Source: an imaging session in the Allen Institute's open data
# Eleven somatostatin cells that need a scene, and one that follows the pupil

In front of a blank grey screen, most somatostatin cells in this patch of mouse visual cortex are quiet. Eleven of the thirteen recorded show almost no activity. One neuron, however, bursts about every four seconds, usually just as the pupil begins to widen. When a picture appears, the roles swap. The eleven respond, and most pictures shut the bursting cell down within a tenth of a second. It returns in the gaps between pictures, and more often still when a picture is left out.

All thirteen carry the genetic label of somatostatin (Sst) interneurons, yet the bursting cell behaves much like their usual opponents, the VIP interneurons. The eleven have a surprise of their own. The pictures that this mouse was trained on drive most of them far less than a film does, and the responses of the strongest depend heavily on what came just before and on where the eye is pointing.

## The circuit and the experiment

Other work has established that Sst cells collect excitation from nearby pyramidal neurons and return inhibition to their dendrites. VIP cells, named for vasoactive intestinal peptide, receive arousal signals and inhibit Sst cells, which inhibit them in return. The two classes divide up the visual world: Sst cells prefer high-contrast stimuli and VIP cells faint ones (Millman et al., 2020, eLife).

This Allen Institute session recorded one plane, 275 µm deep in the primary visual cortex of a 171-day-old male mouse. The cells expressed the calcium indicator GCaMP6f. Response sizes below are percentage increases in fluorescence, after removing fluctuations in the surrounding tissue. Most of the resting light is background, so these percentages understate the responses of dim cells. They are an indirect measure of firing, and a "burst" means a large, abrupt rise in calcium.

The mouse had seen the same eight natural pictures in 15 earlier sessions, in a task that rewarded licking when the picture changed. This was its first passive session, with the spout withdrawn. For an hour, pictures flashed for 0.25 s every 0.75 s. Each repeated about a dozen times before another replaced it, giving 353 changes, and 180 flashes were omitted. Five minutes of grey screen came before and after, and ten showings of a 30-second film ended the session. Pictures are named here by their catalogue numbers.

The mouse moved its wheel for under 3% of the time, so this is a portrait of cortex at rest.

## Eleven cells wait for something to see

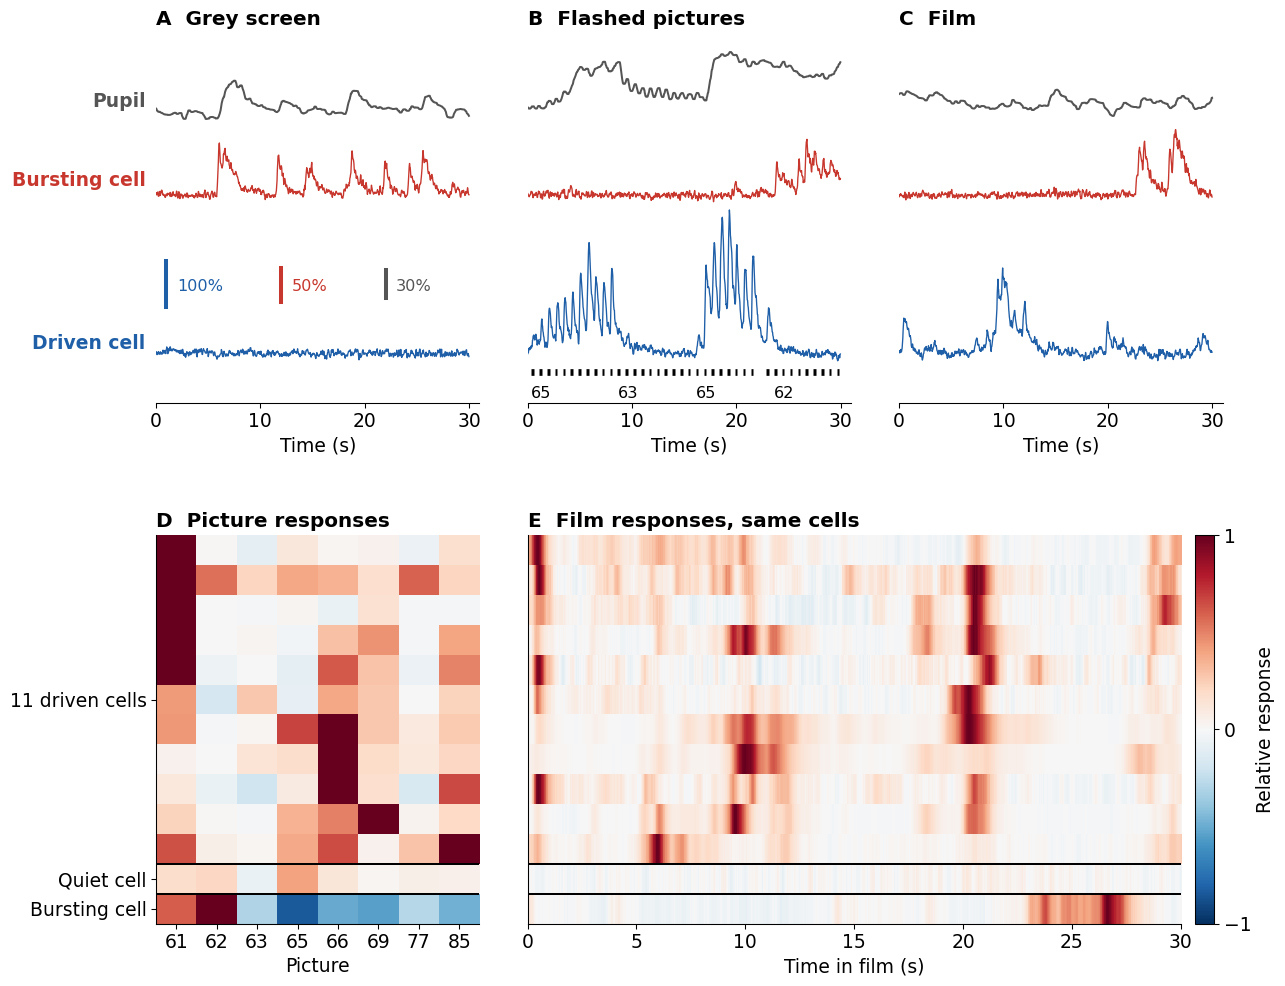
The upper panels show the pupil, the bursting cell and one of the strongest of the eleven "driven" cells under the three conditions. The lower panels show all thirteen cells, scaled so that each responsive cell's peak in each panel is dark red.

In ten minutes of grey screen, the eleven driven cells together produced just two calcium transients larger than 20%. In five minutes of film they produced 416. Low, steady firing could have gone unseen, but strong activity in these cells needed a visual scene.

Every one of them distinguished among the pictures. Two answered their best picture with rises of about 60%, and the other nine with rises of only 1 to 10%. Brightness exaggerates that gap: against each cell's own resting glow, the two rose by roughly 150 to 190% and the nine by 20 to 100%. In the five clearest cases the response was half complete 135 to 175 ms after picture onset. A typical cell gave more than half its best response to just two of the eight pictures.

Their tastes overlapped. Nine of the eleven preferred picture 61 or 66. Picture 61 drove the average cell to 68% of its best response, whereas pictures 63 and 77 reached 7% and picture 62 only 1%. Equally familiar pictures therefore recruited very unequal amounts of Sst activity at this spot.

The film drove the cells harder. All eleven followed it, with correlations of 0.77 to 0.98 between the averages of alternate showings. Their average film peaks were a median 6.5 times their best picture responses, ranging from about twofold to over tenfold. The advantage stayed near sixfold when the mouse was still and only the last 20 minutes of pictures were compared. It was fourfold when counting only the rise within one flash's length. The two strongest cells' largest picture responses did rival the film. On average, eight cells exceeded half their peak together, 20 to 21 seconds into the film.

Shared preferences are what one would expect if neighbouring Sst cells draw on overlapping pools of pyramidal neurons. The film's advantage may come from continuous, moving input. It also offered more scenes to choose from and was less familiar, and this session cannot separate those causes.

## One cell bursts as the pupil widens

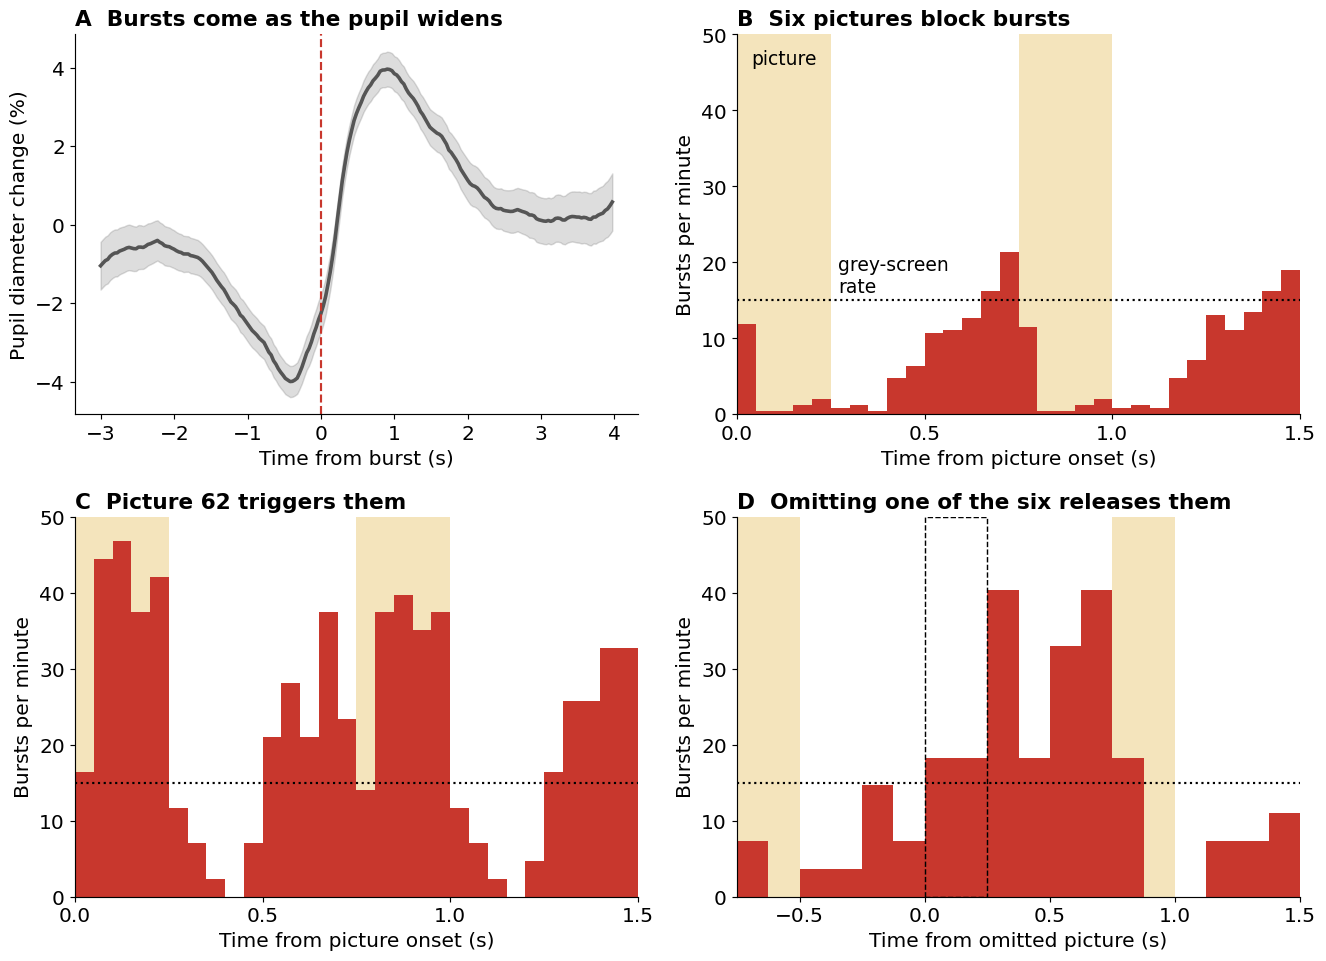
The bursting cell produced 150 bursts on the grey screen. Its rate was 14.6 per minute before the hour of pictures and 15.4 afterwards. Bursts rose by a median 81% in the first period and 50% in the second, matching the cell's dimming. They stayed above half height for about three quarters of a second.

Each tended to fall at the same point in the pupil's small, spontaneous fluctuations (panel A). On average the pupil began to widen 0.4 s before the burst and peaked 0.9 s after it, having grown by 8% of its usual diameter. The pupil widened across 88% of bursts, compared with 44% of arbitrary moments. Conversely, 61% of brisk dilations came with a burst, where chance would give 24%. The cell's activity correlated with the speed of dilation at 0.41 in both grey periods. No other cell exceeded 0.13.

The link held when the wheel was still. It also held during the pictures, beyond anything explained by the pupil's reflex to each flash. Brain movement is an unlikely cause, because the image shifted very little at bursts and the driven cells showed no matching jumps.

The cell marked the onset of dilation, and was no more active when the pupil stayed wide. Because the pupil started first, the likely explanation is a common input: a brief pulse of arousal that reaches both the iris and the cortex, perhaps with a fidget too small to turn the wheel. Acetylcholine and noradrenaline are plausible carriers, but neither was measured.

## Pictures veto the bursts, and omissions release them

Six of the eight pictures almost abolished bursting (panel B). From 0.1 to 0.4 s after their onset, the cell burst only 16 times in 3,436 flashes. That is 0.9 bursts per minute, 94% below the grey-screen rate. The block lifted during the following gap, and the rate was back to 14 per minute around the time the next picture arrived. Picture 61 also blocked bursts, but only after about 0.3 s. Its early bursts, no commoner than on grey, make it look excitatory in the first figure.

Vision largely overruled arousal. During the strongest pupil dilations, the cell burst 26 times per minute late in the gap, but only 2.6 times per minute just after one of the six pictures. When the pupil was not dilating, the corresponding rates were 6.3 and 0.2. Arousal thus seems to set how likely a burst is, while the visual input sets when one is allowed.

An omitted flash left the way open (panel D). A burst followed 34% of all omissions, compared with 11% of shown pictures. This was more than a return to rest: an equal stretch of grey screen, matched for time since the last burst, would have held one in 19% of cases. Omissions that coincided with strong dilation produced a burst 51% of the time, against 24% without dilation.

It is tempting to call this a signal of violated expectation. The rate passed its grey-screen level only once the picture was due, then stayed about twice as high. But the cell also bursts when nothing is expected, and the climb continued a recovery seen in ordinary gaps. Release from inhibition, with some rebound, could explain it equally well.

## The two kinds of cell take turns, but may not control each other

Picture 62, which most driven cells ignored, was the one picture that clearly excited the bursting cell (panel C). Its rate rose to 36 per minute during the flash. It answered 38% of that picture's first appearances and 13% of its repeats.

The film gave a second example. Overall it cut bursting to 3.8 per minute, and 16 of the 19 remaining bursts fell between about 23 and 27 seconds into the clip. The driven cells were then at their quietest, averaging 3% of their peaks against 15% elsewhere.

The simple reading is that the driven cells inhibit the bursting cell, and three results count against it. Picture 63 barely engaged the driven cells yet blocked bursts well. Another lull in the film, nearly as deep, released only one burst in ten showings. And among flashes of the same picture, a larger response in the four strongest driven cells made a following burst no less likely (correlation −0.01). The veto may come from a wider pool of interneurons, or from loss of excitation. These few neighbours alone seem not to account for it.

What is this cell? Suppression by familiar pictures, recovery between them and activity during omissions are the published signature of VIP cells in this task (Garrett et al., 2020, eLife). It could be an unusual Sst subtype, since fine subtypes of interneuron differ in how they follow brain state (Bugeon et al., 2022, Nature). It could also be mislabelled. This mouse line marks some parvalbumin interneurons, about 3% of labelled cells in the upper layers of visual cortex (Hu et al., 2013, Frontiers in Neural Circuits). Activity alone cannot settle its identity.

## The strongest cells are primed by the previous flash

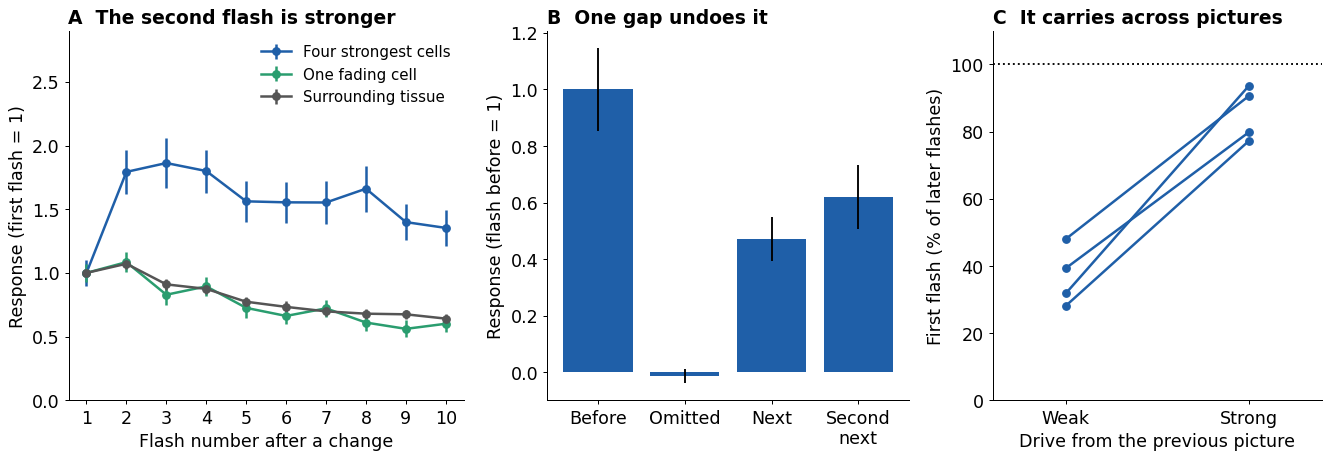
A new picture is the event that this mouse was trained to detect, yet the four most strongly driven cells responded weakly to it. Their response to the second flash was 1.8 times that to the first (95% interval 1.6 to 2.0), after allowing for the fading signal of the preceding flash. Each of the four showed the effect. By the tenth flash they were still at 1.35 times the first response (panel A). The step remained 1.7-fold when the pupil did not dilate after the change.

This priming was short-lived. One omission lengthened the blank from 0.5 to 1.25 s and cut the next response to 47% of its former size, although the picture was the same (panel B). The response after that had recovered only to 62%. None of the four responded to the omission itself.

Priming also carried over from one picture to another (panel C). When the previous picture was one of a cell's three weakest, the first response to the new picture was 37% of the later ones. When it was one of the cell's two best, the first response was already 85%. The small response to a change therefore mostly reflects how little the cell had just been driven, and need not involve recognition of the picture.

Most of the weaker cells also answered the second flash somewhat more than the first. Only one clearly stayed higher, however, and two went on to fade by about 30%. The signal from the surrounding tissue, which includes the processes of many other labelled cells, fell by 36% over ten flashes. Lasting growth with repetition may thus belong to a subset of Sst cells.

Excitatory synapses onto Sst cells are known to strengthen with repeated use, which delays the inhibition these cells supply (Stachniak et al., 2023, Journal of Neuroscience). That is a candidate mechanism, though transfer between pictures would require shared inputs or a lingering change in the cell itself. The indicator is a serious rival, because leftover calcium from any picture can make the next spikes look brighter. If the effect is real firing, the targets of these cells get a flash or two of reduced inhibition after a pause or an ineffective picture.

## Arousal enlarges the driven cells' responses

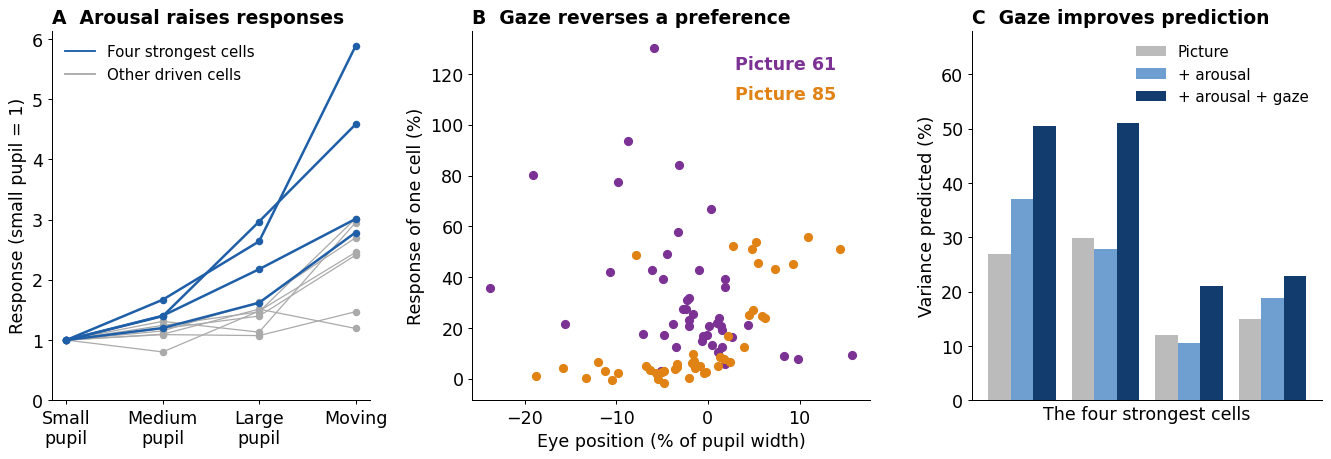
With the mouse still, picture responses were a median 1.5 times larger in the widest third of pupil sizes than in the narrowest (panel A). All eleven cells leaned this way, by factors of 1.1 to 3.0, and six did so reliably. The gain was still 1.4-fold with eye position and time in the session matched. During the rare wheel movements, responses were a median 2.8 times their small-pupil size.

Arousal did very little alone. On the grey screen, a wide pupil raised no driven cell's fluorescence by more than about 1.4%. So arousal acts in two ways in this patch: it enlarges visual responses in the driven cells, and it accompanies bursts in the odd cell when vision allows. The first agrees with reports that locomotion increases Sst activity during visual stimulation but much less so in darkness (Pakan et al., 2016, eLife). The driven cells probably inherit part of this gain from the pyramidal neurons that excite them.

Before 23 movement onsets, the pupil began to widen about three seconds early and was 39% larger by the time the wheel turned. The four strongest cells' picture responses grew about 1.7-fold in those seconds, as their arousal gain would predict, but too unevenly to establish an advance signal. The bursting cell was no more active in the final four seconds than in the four before. Most onsets came during pictures, which may have masked a signal, but large dilations evidently do not guarantee bursts.

## A shift of gaze can reverse a cell's preference

Although its head was fixed, the mouse moved its eye horizontally in occasional jumps and slow drifts. This mattered greatly to the two strongest cells. In the clearest example, one of them gave a 47% response to picture 61 and 4% to picture 85 with the eye towards one side. With the eye towards the other side, the same pictures gave 13% and 38%. Picture 66 remained its favourite at both positions, which differed by only about a sixth of the pupil's width. Panel B shows the reversal, with one dot for each run of repeated flashes.

A general change in excitability cannot raise one response while lowering another, and both trends survived allowance for pupil size and time in the session. Picture and arousal together predicted 37% and 28% of the flash-to-flash variance of these two cells, in stretches of the session set aside for testing. Adding eye position raised the figures to 50% and 51% (panel C), and helped other cells less.

Gaze also shaped the shared film response at 20 to 21 seconds, which was five times larger in the four showings with the eye furthest to one side. Pupil size did not explain this.

The likely mechanism is simple: an eye movement slides a different part of the picture onto the cell's receptive field, the region of the retina that it monitors. Sst cells pool many inputs, but these ones seem to keep enough spatial precision for such shifts to matter. Part of what looks like unreliable inhibition was probably a response to a different retinal image.

## One cell ignores nearly everything

The thirteenth cell responded by less than 1% to every picture and did not follow the film. Yet it was alive. It produced 16 large transients in roughly the first minute of grey screen and about eight in the next four, then only 13 in the whole hour of pictures and none afterwards. It may have been responding to the start of the session, or it may prefer a stimulus that was never shown. Its own glow also dimmed to 40% of its initial level, so some later activity may have been missed.

## How far this reaches

These are thirteen cells in one mouse on one day, picked out by a method that favours active cells, and the bursting cell is a single example whose prevalence is unknown. The focal plane probably drifted, since some cells brightened and others dimmed severalfold. Comparisons between neighbouring flashes are therefore firmer than comparisons of size across the hour. No pyramidal or identified VIP cells were recorded, so every proposed connection remains an inference.

Within those limits, the Sst label here covered two nearly opposite patterns of activity. Most cells reported particular scenes, scaled by arousal and, in the strongest cells, by recent drive. One reported brief rises in arousal, mainly at the moments when the others had little to respond to.

